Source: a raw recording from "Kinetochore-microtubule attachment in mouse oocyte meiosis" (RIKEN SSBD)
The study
The authors use mouse oocytes to ask how the stability of kinetochore-microtubule attachments is regulated in space and time during meiosis I, and how this relates to stretching of the chromosome pairs (bivalents).

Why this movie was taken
The collection images outer and inner kinetochore markers together in live oocytes, in long recordings of the first 5 h of meiosis I and in short ones at later stages. This is a long one. The file name links it to Figure S2A-B; its "Nuf" is unexplained, and no drug or other treatment is stated. Left panel: Hec1-mEGFP (green, outer kinetochore) and tdTomato-CENP-C (magenta, inner kinetochore), a confocal maximum projection of 17 planes 1.5 µm apart, so depth is lost. Right panel: transmitted light, middle plane only. 0.060 µm per pixel, field 27 µm. 16 frames about 19.5 min apart, 0 to 292.1 min; two are missing and black. The stage at the first frame is not recorded. Whole-field jumps are probably microscope re-centring. Images are smoothed, gamma 0.8, with fixed contrast per channel; a weak channel may show mostly background, and bleaching is uncorrected.

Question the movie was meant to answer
Where are the two kinetochore markers over this period, and do their arrangement and their spacing change with time?

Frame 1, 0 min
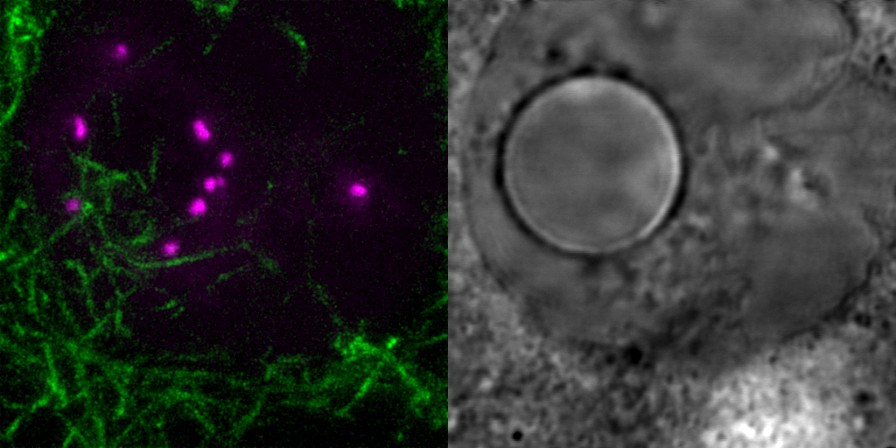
This is a mouse oocyte entering meiosis I, when 20 bivalents (paired homologous chromosomes) must attach to a spindle. CENP-C sits at the inner kinetochore, next to centromeric chromatin; Hec1, part of the Ndc80 complex, forms the outer layer that grips microtubules. As attachments mature, pulling toward opposite poles stretches bivalents, so marker positions and spacing could report how tension and attachment develop.

Here the oocyte still has its germinal vesicle, the large prophase nucleus: transmitted light shows a smooth nucleoplasm and an intact nucleolus about 11 µm across. The nuclear border is lobed, with granular cytoplasm indenting it or lying over it, but the envelope still separates the two compartments: a faint pool of free CENP-C fills the nucleus and stops at its edge. CENP-C is concentrated in only about nine foci, most along the nucleolar rim and one far from it. With 40 centromeres expected, several probably share each focus, as in prophase chromocentres, though projection also merges spots.

Hec1 is not clearly enriched on these foci. It decorates cytoplasmic filaments, probably microtubules bound by the tagged protein, and is largely absent from the nucleus; filaments overlapping the nucleus may lie above or below it. Outer kinetochores therefore appear not to have loaded visible Hec1, and no spindle is present, so inner-outer spacing cannot yet be read.

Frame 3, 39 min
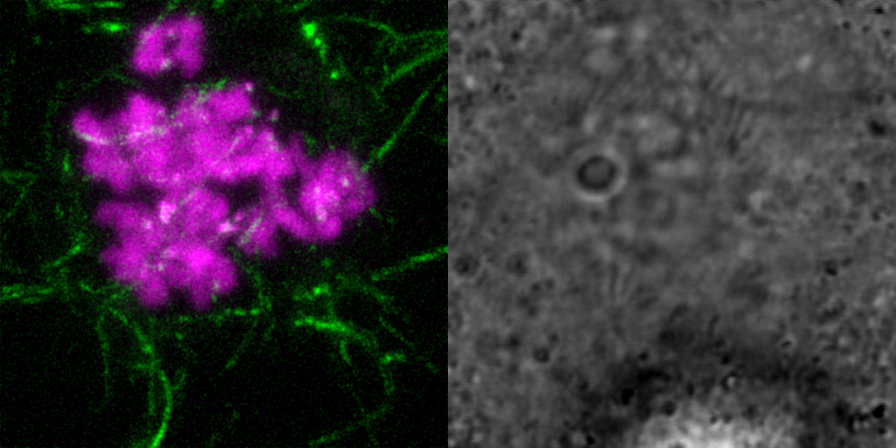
The germinal vesicle has broken down and the oocyte has entered meiosis I: the nuclear border and large nucleolus, both still present at 19 min, are gone by 39 min, leaving only a small ring-like body, perhaps a nucleolar remnant.

Before breakdown, at 19 min, several CENP-C foci had loosened into doublets or small groups, and weak Hec1 had appeared on nearly all of them while the nuclear border still stood. Clustered centromeres were probably separating, and outer kinetochores had begun to load before the envelope opened. Now the CENP-C channel paints whole condensed chromosomes, gathered in a lobed mass about 18 µm across with one group apart. Free tdTomato-CENP-C had filled the nucleus until then, so this pool probably collected along the arms as chromosomes condensed and the nucleoplasm was lost, perhaps joined by protein from the cytoplasm; another chromatin signal in this channel is possible.

Small Hec1-positive spots within the mass are probably kinetochores, while Hec1-decorated filaments cross and surround it. No bipolar spindle is visible, and the chromatin-wide signal hides inner kinetochores, so spacing remains unreadable.

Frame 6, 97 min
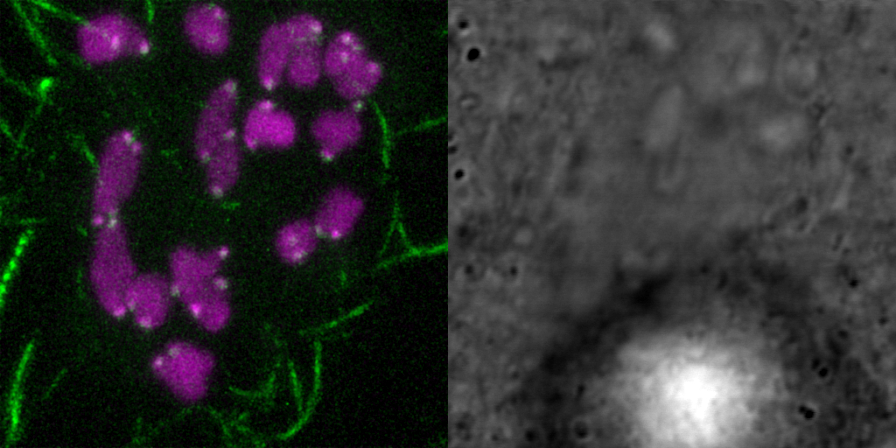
The bivalents have individualised: the crowded chromatin mass of 39 min has become smooth, compact bodies spread over roughly 20 µm, some still touching or overlapping in projection. Condensation probably shortened the chromosomes and released contacts between them. Intervening frames are missing, so the speed is unknown.

Kinetochores are now clear. Small foci containing both CENP-C and Hec1 sit mostly at the chromatin edges and tips, as expected for mouse chromosomes with near-terminal centromeres. Outer-kinetochore assembly has therefore advanced, while CENP-C still also coats the chromatin. Hec1 fringes CENP-C at some foci, but always toward the same side of the field whatever way the kinetochore faces, so this is a fixed offset between channels and not stretching.

Thick Hec1-decorated filaments now lie mainly outside the chromosome area. Among the chromosomes Hec1 instead forms a faint diffuse haze, brighter than the surrounding cytoplasm. In other mouse oocytes microtubules first gather into an apolar, ball-shaped spindle (PMC12214816), and Hec1 on such a ball could give this haze; free Hec1 filling the organelle-poor space left by the nucleus could too. No bipolar spindle or alignment is apparent, and the nucleolar remnant is no longer visible in the imaged plane.

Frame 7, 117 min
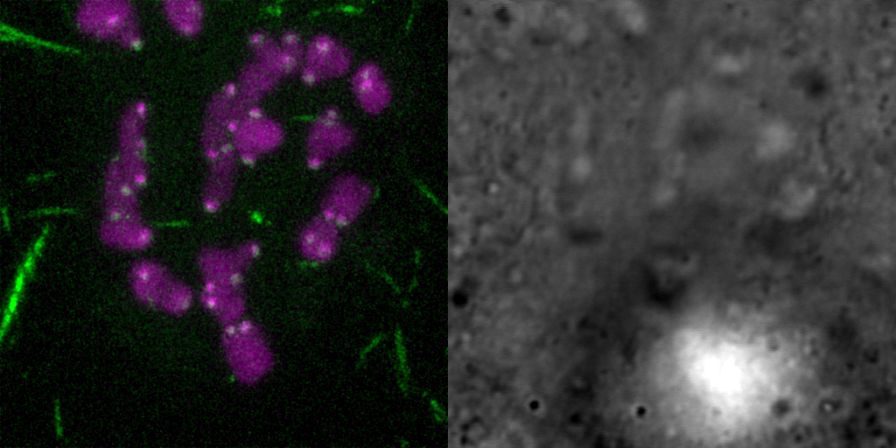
The bivalents are still in early prometaphase, rearranging locally rather than lining up. They lie in a loose, open arc around a chromosome-poor centre. The lowest bivalent has shifted about 4 µm relative to its neighbours and now touches another group, while the chain opposite has opened a gap. These modest, uncoordinated moves fit weak or transient microtubule contacts, or contact between chromosomes; none is seen directly.

In other mouse oocytes, chromosomes move along the surface of a spherical early spindle toward a belt around it (PMC12457643), and this arc could be a start. The diffuse Hec1 haze fills the interior as well as the gaps between chromosomes, which would fit such a spindle, but it shows no poles or fibres and only short filaments cross it, so a spindle remains a guess. The long filaments stay mostly outside the chromosomes, and fewer are in view.

Kinetochores stand out better from the chromatin, many with CENP-C and Hec1 overlapping. Hec1 on them has not risen since 97 min; the clearer contrast comes mainly from CENP-C fading on the arms. They still point in varied directions, including toward neighbouring bivalents, and neither inner-outer separation nor bivalent stretching has clearly increased. The field now cuts off two chromosomes, preventing a full count.

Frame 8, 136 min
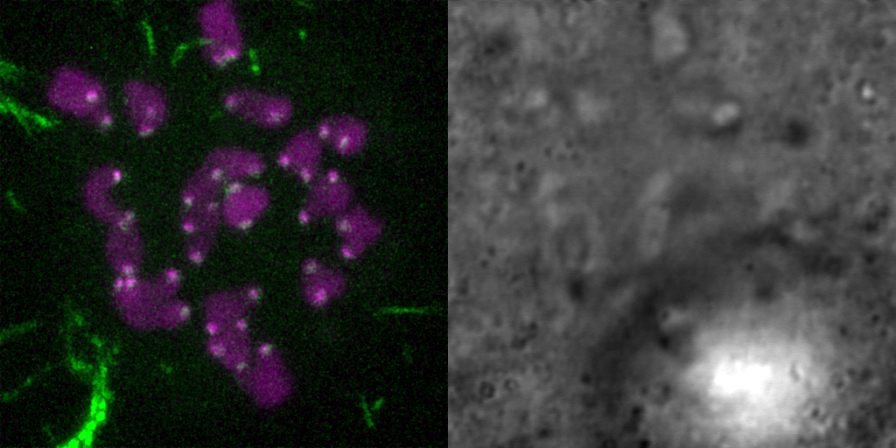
The bivalents remain in early prometaphase, but they are separating further and many kinetochores now face inward. One bivalent has come free from the upper end of the long central chain, and a touching pair on the far side has parted, now leaving gaps of roughly 2 µm. The bivalents there form a loose column, and the open arc looks more like an irregular ring, though several chromosomes remain outside it or in contact.

The inward-facing kinetochores include those of the three outlying bivalents. That would fit early microtubule forces directed toward the interior, which the diffuse Hec1 haze still fills. The haze is roughly 24 by 21 µm with no clear long axis, as expected of an apolar early spindle, although the field edge clips it and it cannot be told from free Hec1 in organelle-poor space. The bivalents do not yet share an axis. The short interior filaments seen at 117 min are gone, and the thick ones stay outside.

Tension is still not apparent. The central rounded bivalent carries kinetochores on opposite sides, about 2.8 µm apart before and 2.4 µm now in projection, a difference that tilt could explain. Hec1 and CENP-C still largely overlap.

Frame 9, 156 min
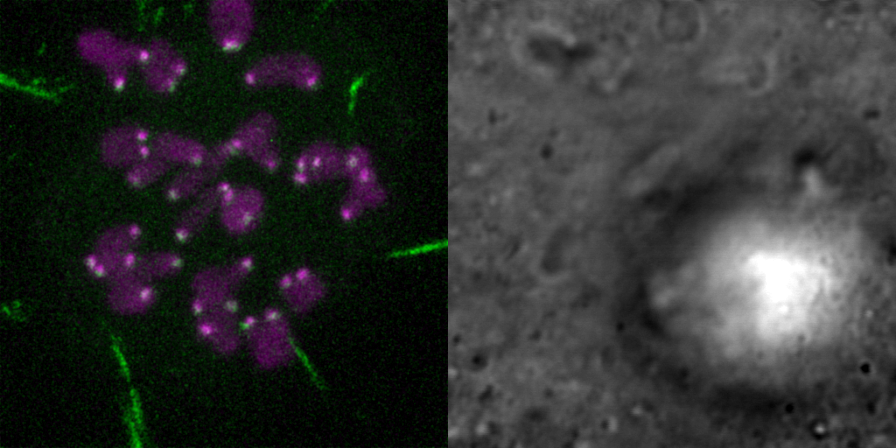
The bivalents are still rearranging without aligning, but a few now look elongated between their kinetochores, the first hint that some may be under tension. The central chain has opened into slender, paler bodies lying roughly parallel, two with CENP-C/Hec1 foci near opposite tips, about 4-4.5 µm apart in projection. An outlying bivalent now carries foci at both ends, about 3.7 µm apart against 2.8 µm before. Poleward pulling could do this, but so could rotation into the projection plane or overlap between neighbours; the central rounded bivalent shows no clear stretch.

The irregular ring of 136 min has broken into clusters: the column on one side has split, its neighbours across the field have regrouped, and upper outliers lie farther from the centre. Any early spindle has therefore not organised the chromosomes into a stable belt. The Hec1 haze still encloses them as a broad, only slightly elongated body, without poles or fibres, while long Hec1 filaments remain peripheral. Hec1 largely overlaps CENP-C, so inner-outer spacing has not measurably changed.

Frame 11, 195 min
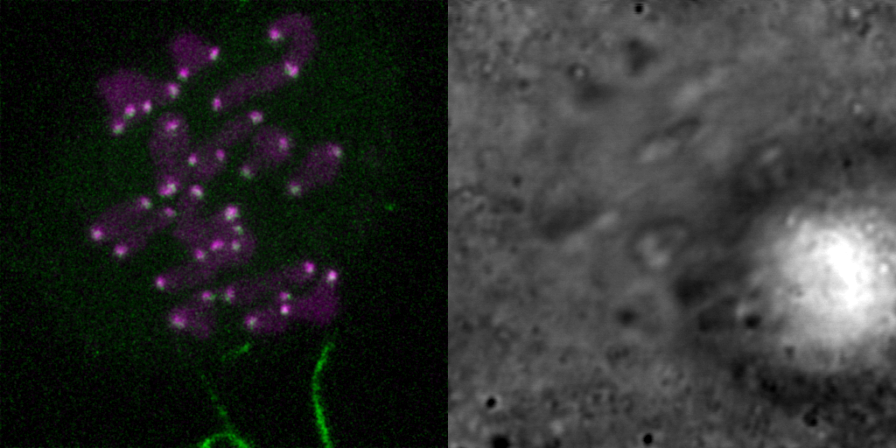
Many bivalents have turned onto one shared oblique axis, the first good sign that they are biorienting on a bipolar spindle. At 175 min most still pointed in varied directions, with kinetochores of the upper groups facing inward; by 195 min many lie parallel, with CENP-C/Hec1 foci at opposite ends, and the scattered clusters have gathered into a broad band. The slender bodies at 156 min already lay near this axis, which strengthens the tension reading.

The Hec1 haze changed shape first. From a nearly round body it had become an oval of about 27 by 19 µm by 175 min, and its long axis lies within roughly 5° of the axis the bivalents share at 195 min. In other mouse oocytes the spherical spindle elongates and its microtubules then stretch the bivalents toward opposite poles (PMC12457643); the same sequence is likely here, though microtubules are not labelled. Long Hec1 filaments persist mainly below the band.

Several kinetochore pairs are now about 3.5-5 µm apart in projection. Poleward pulling probably stretches these bivalents, though turning into the projection plane contributes. Alignment is incomplete: the band is still wide, and an upper outlier keeps its foci on one side. About 38 foci are resolvable, near the 40 expected for homologous kinetochores. Hec1 and CENP-C still largely overlap, with no measurable inner-outer change.

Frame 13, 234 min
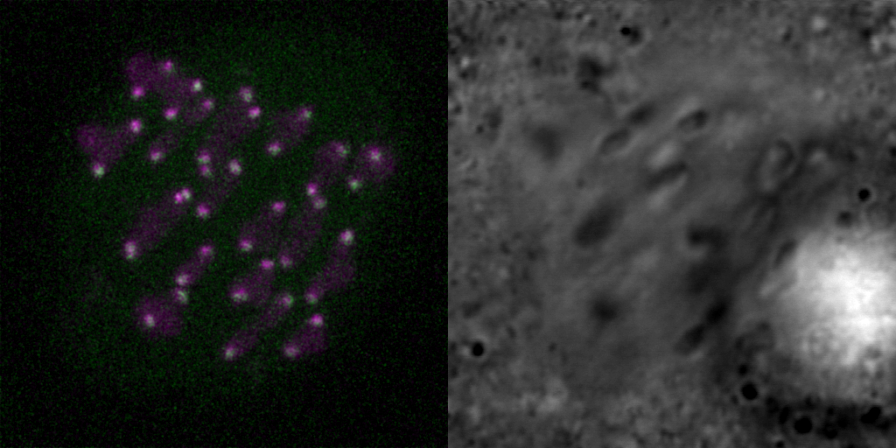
Nearly all bivalents now appear biorientated, but they have not congressed to a plate. Most lie parallel, with CENP-C/Hec1 foci toward opposite ends, yet remain staggered over about 16 µm along the shared axis, much as at 195 min. Orientation is thus running ahead of alignment, probably because poleward and centring forces are not yet balanced. Several outer bivalents bulge sideways from the line between their foci, as if their arms are displaced away from the spindle.

The axis nearly kept its direction until 214 min, then turned roughly 20° as a group. The oval Hec1 haze turned with the bivalents by a similar angle, so they and their surroundings moved as one body, by spindle or whole-oocyte rotation. A smooth, granule-poor zone with oblique striations occupies the same place, which strengthens the case for a spindle. The long Hec1 filaments have left the field or disappeared.

Kinetochore pairs lie about 2-4.8 µm apart in projection, so stretch varies without clearly increasing. About 39 foci are resolvable; Hec1 and CENP-C still largely overlap.

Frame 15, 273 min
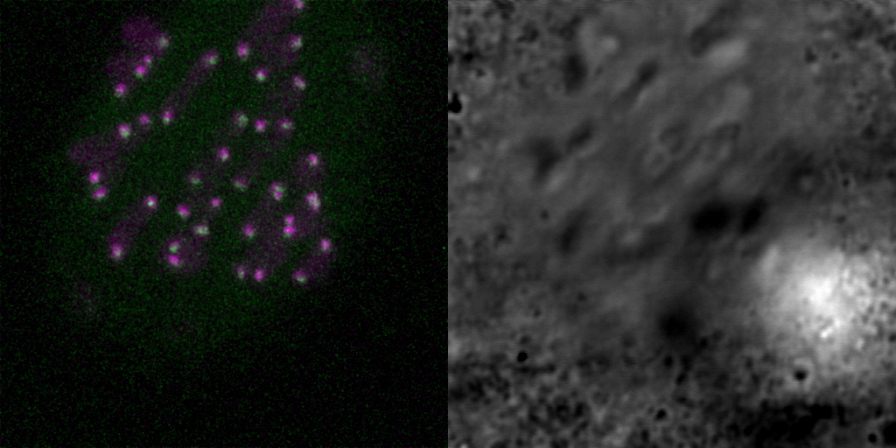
The bivalents remain biorientated without congressing, so the oocyte is still in prometaphase about four hours after envelope breakdown. Most lie parallel, with CENP-C/Hec1 foci at opposite ends, but stay staggered over roughly 16-18 µm along the axis. The middle of the array drew together slightly at 253 min, then spread out again, suggesting continued movement along the spindle, though rotation in depth could contribute. The shared axis has steepened by no more than about 10°.

Two faint, diffuse patches now flank the array, about 22 µm apart and roughly along its axis; they were also present at 253 min. They may mark spindle poles, with bivalents pulled between them, but neither marker identifies poles, and another oocyte of the set carries several such patches, some along its flanks.

Clear pairs span about 2.5-4.5 µm in projection, so stretch has not risen. Some foci form close doublets, which could be overlapping neighbours or separated sister kinetochores. The Hec1 fringe seen at many foci points the same way across the field, as a fixed offset between channels would. Once that is allowed for, Hec1 averages at most a few tens of nanometres outward of CENP-C, no more than in early prometaphase, so inner-outer spacing appears unchanged.

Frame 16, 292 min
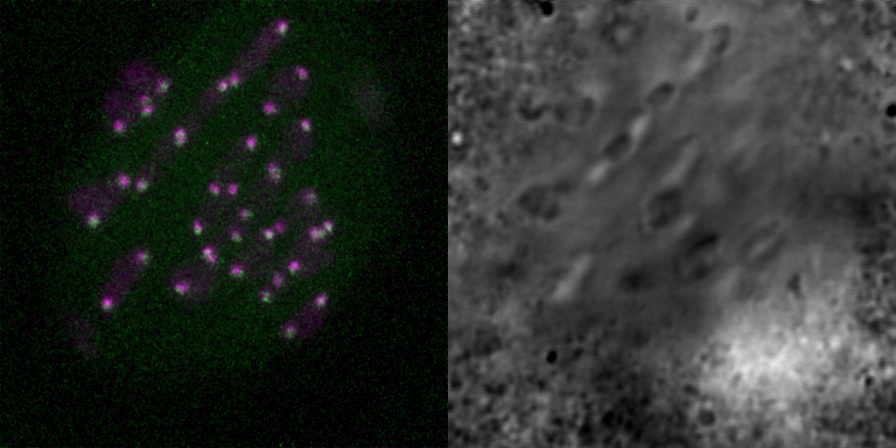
The bivalents stay biorientated but still have not congressed, so the recording ends in prometaphase. Along one edge of the array, three lie nearly end to end over about 13 µm, with neighbouring kinetochores almost touching. Transmitted light shows the same row in its middle plane, so the stagger is not just a projection effect. One bivalent has moved closer to a diffuse flanking patch, with its nearest kinetochore now about 2.5 µm away instead of 3.4.

The patches keep their 22-23 µm separation, and the oval Hec1 haze, about 24 by 18 µm, fills the granule-free zone with its long axis within about 10° of the bivalents' own, supporting a stable spindle. Poleward pulling is probably stretching bivalents while centring forces remain too weak or unbalanced; the cause is not visible. Attachments in mouse meiosis I are known to be unstable and to need a long time to stabilise (PMC7253481), so incomplete alignment at this age need not be a defect.

Clear pairs span about 2.5-4.3 µm, within the earlier range. Hec1 and CENP-C still largely overlap. The main changes since envelope breakdown are therefore the elongation of the Hec1-rich zone and the turning of kinetochores onto its axis, with some apparent bivalent stretch but no inner-outer separation that grows with time.

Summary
Kinetochores link chromosomes to spindle microtubules; in meiosis I, the homologous kinetochores of each bivalent must face opposite poles. At 0 min this oocyte was still in prophase: CENP-C marked about nine centromere clusters, mostly around the nucleolus, while Hec1 decorated cytoplasmic filaments, probably microtubules. Weak Hec1 reached nearly all clusters by 19 min, before the germinal vesicle broke down between 19 and 39 min; CENP-C signal then coated the condensed chromosomes. By 97 min individual bivalents carried small CENP-C/Hec1 foci, with Hec1 close to its later level, and a diffuse Hec1 haze, possibly an early spindle, surrounded them. From 97 to 156 min bivalents rearranged with varied orientations. The haze became oval by 175 min, and by 195 min many bivalents had turned onto nearly the same axis. By 234 min nearly all appeared biorientated, probably on a bipolar spindle seen only indirectly, as this haze and a granule-poor striated zone; haze and bivalents also rotated together. Some bivalents looked stretched, which fits poleward pulling. They remained staggered along the axis to 292 min, more than four hours after breakdown, without forming a plate.

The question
Partly answered. Arrangement clearly changes: CENP-C goes from prophase clusters without clear Hec1 (0 min), to clusters with weak Hec1 (19 min), to scattered foci containing both markers (97-156 min), to about 36-39 foci mostly paired along a shared axis (195-292 min). Spacing between homologous kinetochores is suggestive: one outlying bivalent went from about 2.8 to 3.7 µm by 156 min, and pairs spanned roughly 2-5 µm from 195 min, typically near 3 µm, without a further rise. Tilt and projection prevent a firm stretch measurement. Inner-outer spacing shows no change that can be resolved: a fixed offset of about 80 nm between channels explains most Hec1 fringes, and the remaining outward offset averages about 5-30 nm at every stage from 97 min. That is below one 60 nm pixel, and CENP-C on the arms could bias it, so a small change could be missed.

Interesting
1. Bivalents biorientate long before they congress (234-292 min), with three nearly end to end at 292 min. Orientation and centring may be separable, with centring forces weak. Two companion oocytes also lack a plate at the end of their recordings, so this is not peculiar to one cell, but all express the same tagged proteins and the treatment is unstated. Compare uninjected oocytes, and image microtubules and poles through anaphase.

2. CENP-C signal on chromosome arms falls about threefold from 97 to 292 min, while the focus signal above the arms stays roughly steady; two companion oocytes show the same trend. Bleaching should dim both and the display is not saturated over this period, so arm-bound protein is probably released or redistributed to centromeres. Confidence is moderate to good. Measure ratios on raw data, with photobleaching recovery and lower expression.

3. Long Hec1 filaments leave view by about 214-234 min here, and nearly vanish late in both companions, although the Hec1 haze was present from 97 min and brightens only gradually. Loss of cytoplasmic filaments and build-up of the spindle-like zone may be separate events, not one transfer. Confidence is low, because the field is small and re-centred and the haze could include free Hec1. Image whole oocytes with a microtubule marker, and test both structures with nocodazole.

